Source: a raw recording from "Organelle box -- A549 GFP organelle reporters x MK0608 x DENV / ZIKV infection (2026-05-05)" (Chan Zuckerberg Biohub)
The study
Live human lung adenocarcinoma A549 cells, each well with one GFP organelle marker and one mCherry virus reporter, are filmed with or without dengue (DENV) or Zika (ZIKV) virus, in solvent (DMSO) or MK-0608, a blocker of viral genome replication.

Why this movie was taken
One of 16 fields of well B2, the uninfected DMSO control; fields may overlap and are not independent replicates. MK-0608 (30 µM) uninfected fields are in well B3. Top left: GFP-SEC61B (endoplasmic reticulum), maximum projection that may miss part of the cell depth. Top right: label-free phase, one plane. Bottom left: mCherry pAL40, a DENV infection sensor; from general knowledge, such sensors are ER-anchored and move to the nucleus when cut by viral protease. Bottom right: merge, GFP green, mCherry magenta. Spinning-disk confocal, 0.353 µm per pixel. Only 4 frames, at 0, 6, 12 and 18 h after the first, so cells can move, divide or detach unseen. Fixed contrast, gamma 0.7; bright parts can saturate. No bleaching, drift or focus correction. The field was not chosen for what it shows and may be uneventful.

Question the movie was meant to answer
Without virus or drug, how do the cells, their ER marker and the sensor look over 18 h, and does anything change?

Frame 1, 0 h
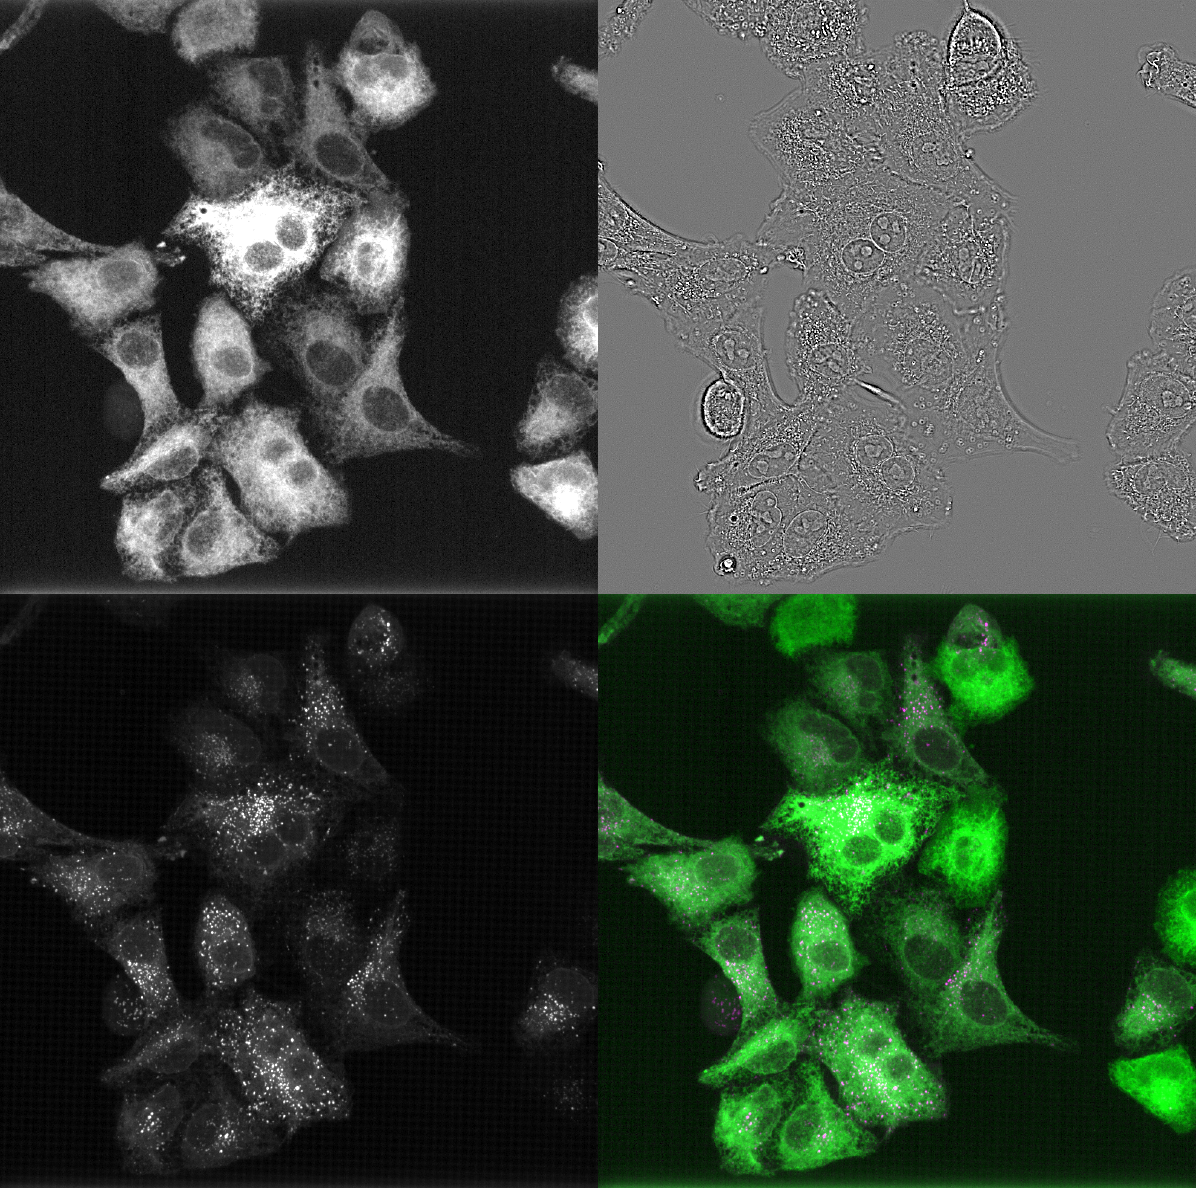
These are A549 lung carcinoma cells growing as a loose epithelial island with open substrate around it. GFP-SEC61B, a tail-anchored subunit of the translocon through which new proteins enter the ER, marks the ER membrane. The sensor should also sit on the ER; in infected cells, viral protease would be expected to cut it and send mCherry into the nucleus, as in a similar DENV reporter [PMC9640912]. With no virus here, the movie asks how ER and sensor behave on their own, the baseline for judging infection.

At the start most cells look healthy: flat and adherent, with nucleoli clear in phase. Their ER is continuous with the nuclear envelope, seen as a SEC61B rim around darker nuclei, dense near the nucleus and opening into a lacy network at thin edges. SEC61B level varies widely between neighbours, probably reflecting unequal transgene expression. Two cells, the brightest central one and a broad one below it, appear binucleate, perhaps after failed cytokinesis.

The sensor is lower in nuclei than around them but not absent: nuclei typically hold about 60% of the nearby haze, against about half for SEC61B. ER above and below the nucleus probably adds much of this, and a little free mCherry may add the rest. Besides a faint ER-like haze and nuclear rim, the sensor forms bright cytoplasmic puncta, often clustered beside the nucleus. These may be lysosomes, where acid-resistant mCherry can be released from its fusion partner [PMC3931630], or aggregates; no marker distinguishes them. Two cells are rounded and phase-bright, a SEC61B-poor one beside the island and a sensor-rich one perched on a neighbour at its top. Either could be entering mitosis, loosely attached or dying.

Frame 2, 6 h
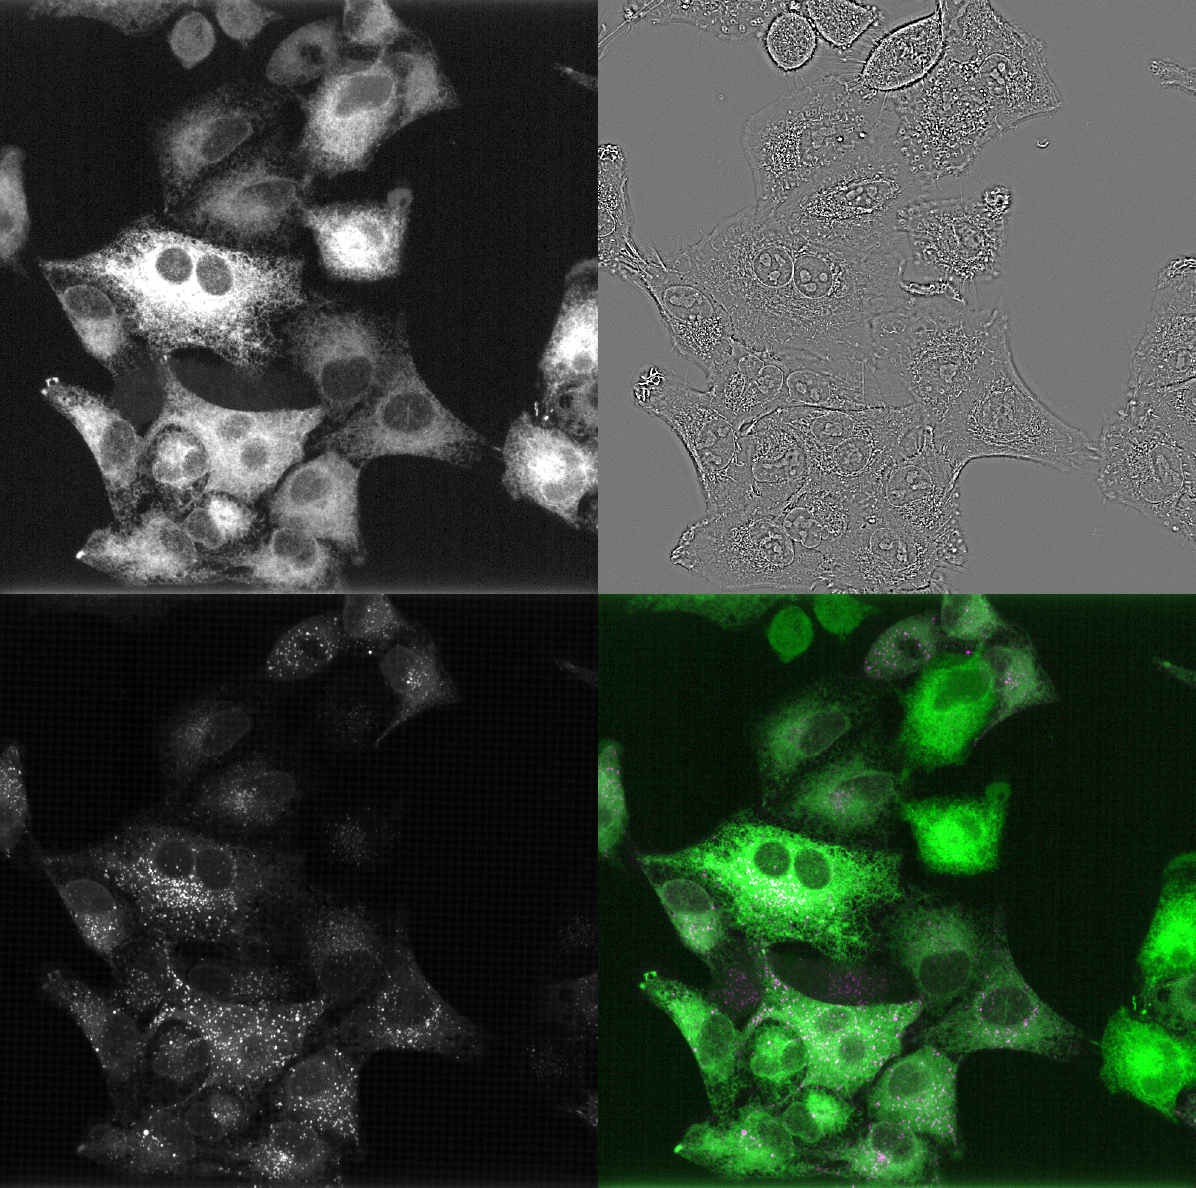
The island is dividing and rearranging, with no sign that the sensor has been activated. The rounded, SEC61B-poor cell has gone, and two flat, equally SEC61B-poor cells with faint sensor puncta now lie near its former place. Division followed by spreading is the simplest explanation, favouring the earlier mitosis reading over dying, but the division itself fell between frames. Their shared dimness fits SEC61B level being inherited. At the upper edge, one large cell with almost no sensor has likewise been replaced by two rounded, phase-bright, sensor-poor cells of matching SEC61B level, probably its daughters. The sensor-rich phase-bright cell, or one very like it, is still there as a thick spindle. Mitosis in human cell lines lasts about 45 min [PMC5077699], so if it is the same cell, one long mitosis is unlikely and loose attachment fits better.

The bright central cell still has two nuclei within one continuous ER, supporting true binucleation. It has spread and its nuclei have moved about 30 µm, and its ER now opens into a clearer peripheral network, as expected when the cytoplasm thins. Its sensor-poor neighbour has contracted away from the island and carries a small bleb, perhaps just from migration. Among the lower cells, one sits within a dark ring, possibly overlapped or engulfed by its neighbour; a projection cannot tell.

Sensor puncta regroup. Nuclei keep less sensor than the cytoplasm around them in most cells, so nothing suggests protease cleavage.

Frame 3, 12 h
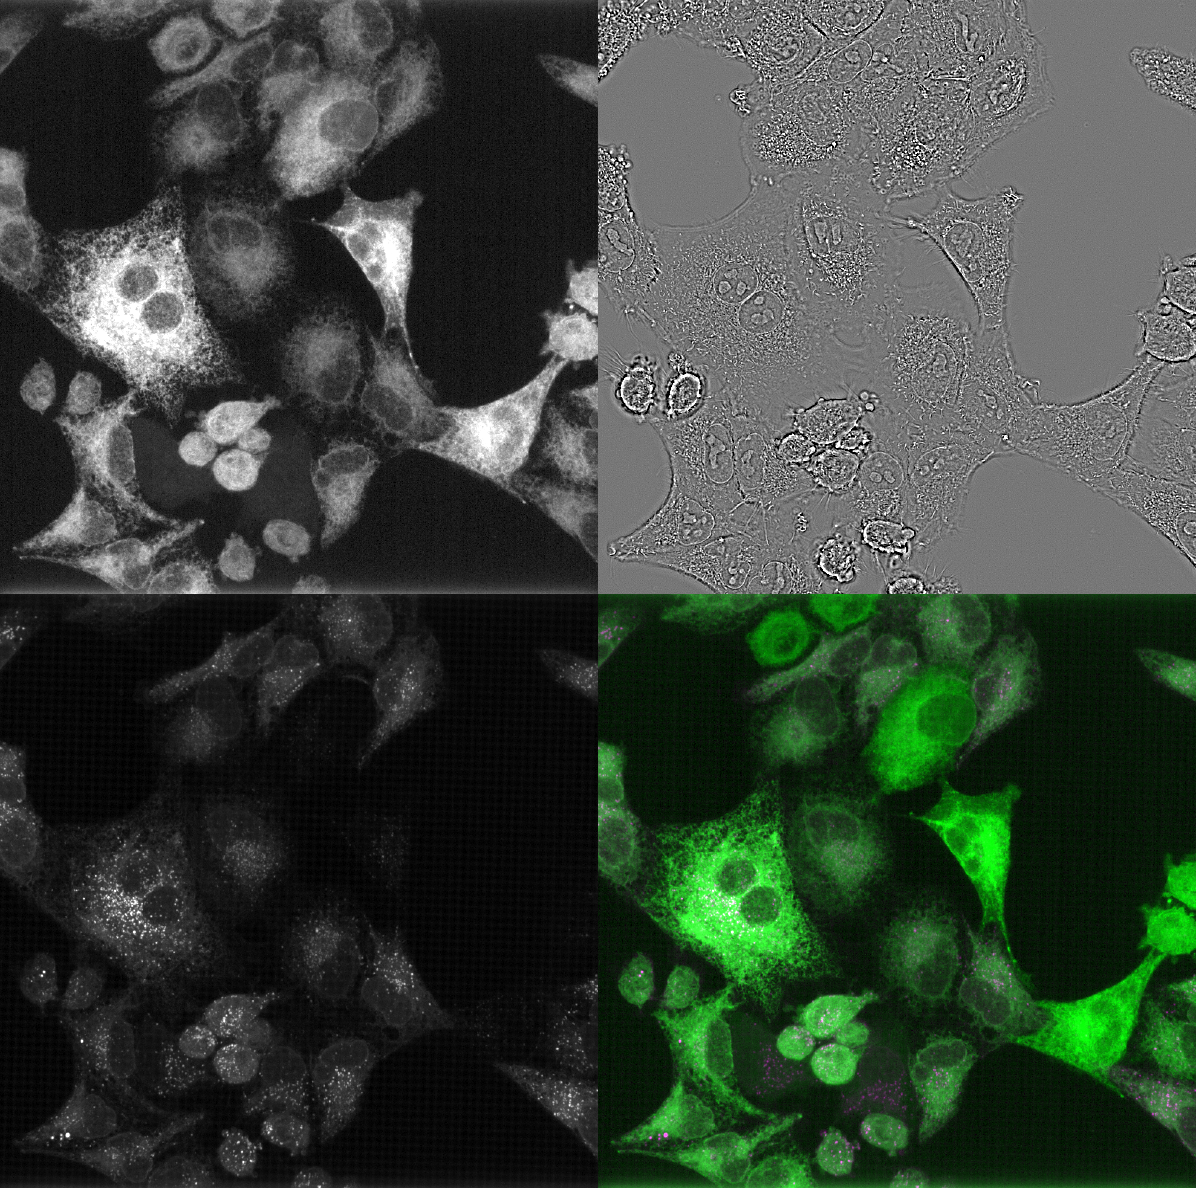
Division now seems to dominate: small, rounded, phase-bright cells lie in pairs at the left edge and bottom of the island, and a sensor-poor pair sits at the edge of the neighbouring group. SEC61B agrees to within about 15% inside each pair, as expected of recent daughters not yet respread, though no division was caught. Where the broad binucleate cell lay, four rounded, blebbing cells of unequal size now cluster between the SEC61B-poor pair. Their SEC61B levels are similar, but their sensor levels differ up to twofold. A four-way division of the binucleate cell could explain them, since binucleate cells often carry extra centrosomes. The ringed cell beside it can no longer be found either, so two neighbours dividing fits at least as well, and rounding from stress or death would look similar.

The central binucleate cell has not divided; its two nuclei and lacy ER persist, so binucleation alone has not forced division. Its contracted neighbour has stretched into a tapered shape with a thin tail, and its bleb has shrunk to a small tuft at the same corner, supporting migration over dying. It holds several dark nuclear compartments, perhaps lobes or multiple nuclei.

In flat cells the sensor is still mostly lower in nuclei than around them. The nuclear share has risen slightly, but SEC61B's has risen with it, which points to cell thickness rather than cleavage. The sensor's diffuse glow in rounded cells probably has the same cause, a trap when scoring infection.

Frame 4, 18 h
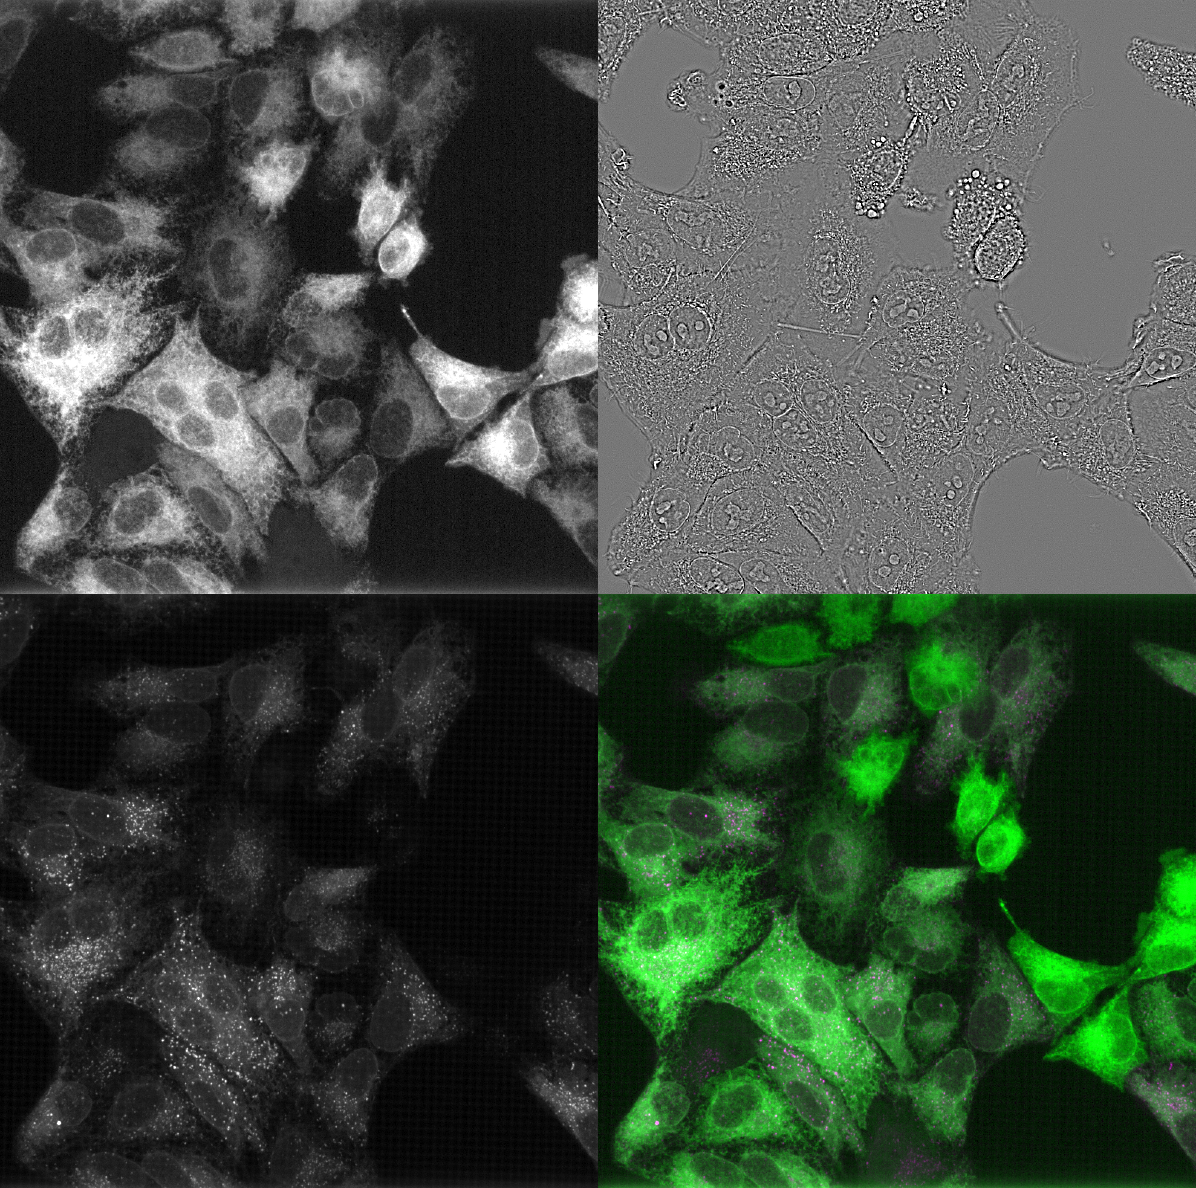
The dividing cells have gone back to interphase: no rounded pairs remain in the lower island, and flat cells with ER networks fill that space. This favours mitosis over death. With the cells flat again, nuclei stand out below the cytoplasm in the sensor, supporting thick cytoplasm rather than cleavage as the cause of the earlier diffuse glow.

Where the four rounded cells clustered, a broad cell now holds three nuclei in one continuous ER, beside a mononucleate cell with about 40% less SEC61B around its nucleus. One possibility is a multipolar division that separated only one daughter while the other three stayed or fused together. The unequal brightness does not favour it, and unseen migration or division of two neighbours could also bring these cells here.

Three SEC61B-high, sensor-poor cells, including the tapered one, each appear to have been replaced by two with the same marker balance, suggesting division. Some possible daughters have lobed nuclei, perhaps from chromosome missegregation. One of the tapered cell's likely daughters is blebbed, from incomplete respreading or stress.

The older binucleate cell keeps migrating, its nuclei a further 29 µm along, still undivided. Sensor puncta persist but are about 30% fainter than at the start, while the haze has not dimmed. Nuclei typically hold about two thirds of the nearby sensor haze, and relative to SEC61B at the same spots this has hardly changed since 0 h. Over 18 h, this uninfected field changes mainly through growth and movement, without visible sensor activation.

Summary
A549 cells grow as a loose epithelial island. GFP-SEC61B shows each cell's ER, from the nuclear envelope to a lacy edge network. The sensor gives a faint ER-like haze plus cytoplasmic puncta, with a weaker but not absent signal over nuclei. At 0 h most cells are flat, with open substrate around them; a rounded, SEC61B-poor cell lies at the island's side and a second phase-bright cell at its top. By 6 h two flat SEC61B-poor cells lie near the first one's former place, probably its daughters, and a sensor-poor cell at the upper edge has been replaced by two. At 12 h several small rounded pairs and a cluster of four rounded cells appear, most simply a burst of division. In rounded cells the ER network is no longer resolved and the sensor glows diffusely. By 18 h flat interphase cells with ER networks fill the lower island, including one with three nuclei, and three SEC61B-high cells each seem replaced by two. A central binucleate cell stays undivided but migrates about 20–30 µm in each interval. Divisions and lineages are inferred, since none was caught between frames.

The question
The movie answers partly. Without virus or drug, the flat cells keep a continuous ER. Their nuclei typically hold about 0.6–0.75 of the nearby sensor haze at 0, 6, 12 and 18 h, and the ratio to SEC61B at the same spots stays flat, so no cleavage signal is visible. Nuclei are not dark, so infection should be scored as a rise above this baseline. What changes is growth, cell shape and position: cells cover about 45–50% of the field at first and 65% at 18 h. Sensor puncta persist but lose about 30% of their contrast, mostly by 12 h, while the haze does not dim. Puncta also dimmed with steady haze in two other fields of this well and one MK-0608 field. Uniform bleaching or dilution of all sensor therefore fits poorly; faster turnover, or bleaching of slowly renewed puncta, remains possible. At 12 h, diffuse sensor in rounded cells could mimic activation, but at 18 h flat cells fill that area. One field with four time points cannot give a false-positive rate, division rate or drug comparison, and brief changes would be missed.

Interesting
1. A binucleate cell (0 and 6 h) is followed by four rounded cells (12 h), then a three-nucleus cell beside a dimmer mononucleate one (18 h). This could be multipolar mitosis with failed cytokinesis; incomplete multipolar mitosis is one source of multinucleate cells in other human epithelial lines [PMC5355243]. Two neighbours dividing fits as well, since a ringed neighbour also disappears and the four cells differ twofold in sensor. Confidence is low; filming every 5–10 min with labelled chromatin and centrosomes would test it.

2. Some SEC61B-high cells have divided-looking or lobed nuclei, in the tapered cell at 12 h and an upper cell at 18 h. ER membranes that wrap misaligned chromosomes can promote missegregation [PMC9066052], so excess ER membrane protein might contribute, but A549 nuclei are often irregular. The shape is fairly clear, the link to SEC61B a guess. Nuclear shape could be scored against SEC61B level, with parental cells as control.

3. Sensor puncta are prominent even in SEC61B-poor cells and sparse in some SEC61B-high ones, so GFP bleed-through is unlikely to explain them. They could be lysosomes holding undegraded mCherry, for example after ER-phagy, or aggregates. They also occur with MK-0608. Their presence is certain, their identity unknown. LysoTracker or LAMP1, and bafilomycin, would help separate these.

